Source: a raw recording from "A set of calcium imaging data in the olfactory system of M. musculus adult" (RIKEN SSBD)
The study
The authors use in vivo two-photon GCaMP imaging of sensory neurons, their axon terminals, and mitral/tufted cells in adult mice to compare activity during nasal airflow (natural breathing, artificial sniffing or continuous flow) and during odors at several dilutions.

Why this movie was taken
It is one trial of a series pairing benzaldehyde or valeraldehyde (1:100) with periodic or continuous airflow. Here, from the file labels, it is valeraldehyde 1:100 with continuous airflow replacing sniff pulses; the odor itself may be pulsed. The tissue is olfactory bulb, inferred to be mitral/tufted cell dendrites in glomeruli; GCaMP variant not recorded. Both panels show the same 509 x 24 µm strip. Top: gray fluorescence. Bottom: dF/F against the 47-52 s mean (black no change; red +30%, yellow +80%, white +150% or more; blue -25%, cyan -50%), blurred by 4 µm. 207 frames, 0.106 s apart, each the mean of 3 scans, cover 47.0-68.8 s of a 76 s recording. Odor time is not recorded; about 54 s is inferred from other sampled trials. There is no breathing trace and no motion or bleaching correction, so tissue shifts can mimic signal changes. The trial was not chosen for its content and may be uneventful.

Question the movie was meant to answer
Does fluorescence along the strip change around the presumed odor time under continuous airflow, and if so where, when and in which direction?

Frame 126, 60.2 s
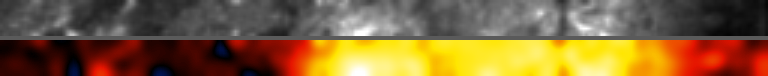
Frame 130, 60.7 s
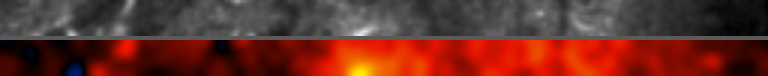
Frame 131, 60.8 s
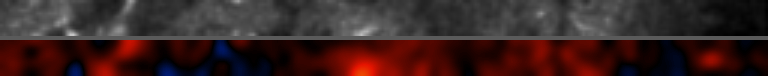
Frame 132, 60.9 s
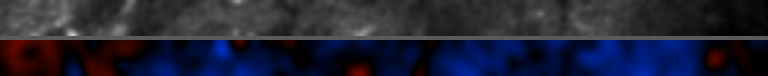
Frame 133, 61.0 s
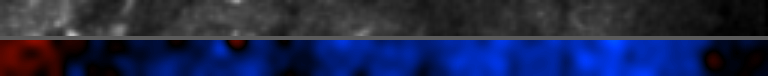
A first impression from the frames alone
The region used as a stable control rises as the odor bouts end, a possible offset or disinhibition response. Seen: the outermost flank sits at or slightly below baseline with patchy dips from about 58.1 to 59.4 s. It is then raised by up to roughly 10% from about 60.8 s, just as all active tufts fall below rest. The rise stays clear through about 64.4 s and is gone or patchy by 65.0-66.3 s. It has a sharp inner edge and roughly mirrors the suppression next to it. The notes treat this flank as a near-flat reference. Inference: it could be a weakly odor-inhibited glomerulus that is released or rebounds at odor offset, or one driven by the returning airflow. A tilted focus shift would also give opposite signs at opposite ends, so the point bears on drift as well.

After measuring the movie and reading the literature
A quiet bystander area brightens when odor stops
When pulses of valeraldehyde ended, small spots at one edge of a strip of mouse olfactory bulb brightened for some seconds while nearby areas dimmed; this was seen in 3 of 3 valeraldehyde trials and 0 of 3 benzaldehyde trials from what looks like one place in one mouse, and its cause was not tested.

In this strip most tissue is excited by valeraldehyde bouts and falls 40-50% below rest when they end. The outermost 45 um does the opposite: in the main movie it reaches about +10% just after the last response and is back at baseline by 66 s. That part of the first reader's account holds. The flank mean was not at or below rest during odor, however, but 3-9% above it, much of which may be stray light from bright neighbours; only some spots dip.

The rise repeats in a limited sense. Spots chosen in one valeraldehyde trial rise at odor end in 3 of 3 valeraldehyde trials (to +21, +23 and +13%) and in 0 of 3 benzaldehyde trials. The whole-flank mean steps up in only 2 of 3; in periodic trial 55 it merely stays at +5%. All six trials seem to come from one field, benzaldehyde was recorded first, and three against three cannot reach a two-sided p below 0.10.

Artefact is unlikely but not excluded. A small tissue shift follows odor onset, with a larger vertical part in the valeraldehyde trials. Yet it predicts under 1% in the spots, and it persists at 66.5-68.8 s when the rise has gone. The dark end of the strip does not brighten. Frame averaging, smoothing and uncorrected offset were the same in the trials without a rise. Axial motion could not be tested.

In trial 55 the spots beat at the sniff period after odor with about three times the pre-odor amplitude, nearly in antiphase with the central tuft; motion predicts a negligible beat, and benzaldehyde trial 50 shows no change. This is one trial of each. Absolute phase was not stable to the assumed period, so only relative phase is claimed.

The best account is a local calcium OFF response in tissue weakly affected by valeraldehyde. What is seen is the timing, place and difference between two sets of trials. Disinhibition or rebound is untested and only partly supported: without a stray-light correction the spots dip late in odor in 1 of 3 valeraldehyde trials, benzaldehyde shows similar corrected dips without rebound, and the climb in the main movie starts about a second before odor end. Lingering odor or slow excitation fits nearly as well.

The kind of response is known. PMC13066794 reports seconds-long inverted OFF responses of mitral/tufted dendrites in mouse glomeruli and mentions rebound excitation. Only the sniff pacing might be new. A safe practical conclusion is that this flank should not serve as a stable reference. Interleaved odors, odor-free trials, a stimulus trace, more periodic trials, further mice and imaging of sensory axons at the same place would decide the rest.

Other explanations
1. Focus or tissue shift (about 8%). A shift follows odor onset in every movie, and its vertical part is larger in valeraldehyde (0.2-0.3 native pixel) than benzaldehyde (0-0.1), which counts against my reading. But fitted outside the spots it predicts -0.2 to +0.9% in valeraldehyde spots after odor (seen: +13 to +23%), and the same shift at 66.5-68.8 s goes with spots at -0.5 to +3.3%. Sharpness in 53 is 0.195 both late in odor and after it. In all movies sharpness falls as the flank brightens (r -0.44 to -0.66). Odor-specific axial motion is untested.

2. Stray light or offset (about 2% for the post-odor rise). Dark zone -0.002, flank +0.019 in 53, with neighbours falling. It likely explains much of the onset step.

3. Slow or late excitation by valeraldehyde, e.g. lingering odor at a sensitive receptor (about 30%). For: gradual start, odor specificity. Against: step at odor end. Undecided.

4. Renewed drive by plain airflow (about 15%, can combine with the others). For: sniff pacing in trial 55. Against as sole cause: no such rise after benzaldehyde.

5. Session order or state: benzaldehyde files 48-50 precede valeraldehyde 52-55, so 'odor-specific' cannot be separated from 'later in the session'.

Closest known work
PMC13066794 (opened in passages) is nearest: mesoscale two-photon GCaMP6f imaging of mitral/tufted dendrites in mouse glomeruli. Odors activate nearly exclusive ensembles during and after odor; ON and OFF vectors are anticorrelated (median 123.8 degrees) and OFF responses last seconds; its discussion names rebound excitation of glomeruli after suppression during odor. Same: tissue, signal, timescale, opposite sign to the odor-activated glomeruli. Differs: population analysis, 5-s odors; passages returned for sniff, respiration and airflow describe no controlled nasal airflow or sniff-paced OFF activity. Left as new: at most the sniff pacing of the OFF signal, seen in one trial.

PMC4219419 (opened): occasional mitral off-responses, rare in glomerular interneurons, none in almost 1000 external tufted cell-odor pairs. PMC3578271 (opened): OFF responses in juxtaglomerular cell bodies, with synthetic dye. PMC3610170 (opened): apparent offset responses in awake mice from sniff bursts. PMC8127944 (opened): cites inhibition-induced rebound in tufted cells. PMC8059884 (opened): M/T suppression mostly mirrors reduced glutamate input, a caution against assuming lateral inhibition. PMC6397952 (opened): some M/T cells signal concentration decrements. PMC11908152 and PMC8275716 (opened; no passage matched) and PMC5719977 (opened): nothing closer in the passages returned.

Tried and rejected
Withdrawn: the earlier statement that absolute sniff phase moved from -91 to +125 degrees; absolute phase depends on the assumed period, only phase relative to the tuft is stable. Withdrawn: that the whole flank rises at offset in every valeraldehyde trial; in 55 its mean does not.

Rigid shift (linear and true image shift), sharpness and detector offset do not explain the rise. Circular choice of spots was answered by held-out selection; spots chosen in benzaldehyde trials rise at most +8.6% in their own trial and +2.7% in other benzaldehyde trials. Smaller contrary signals: benzaldehyde flanks linger briefly above baseline after odor (1-s maxima +4.8, +1.6 and +3.2% in 50, 48 and 49), and 49 shows a small late bump (+1.1% at 5-6.5 s). The color panel agrees (mean red minus blue, late to post: 53 19 to 46, 52 21 to 53, 55 29 to 28; 50 46 to 4, 48 10 to -15, 49 20 to -2) but shares the same raw data.

Could processing make it? Frames are means of three scans, smoothed, with offset not subtracted; this changes size and blurs edges, but identical processing of benzaldehyde trials gives no such rise. Excerpting hides 68.8-76 s. Frame interval 0.106 s resolves the 0.6 s sniff with about 5.6 samples. No duplicated frames; 0.1% of pixels saturated.

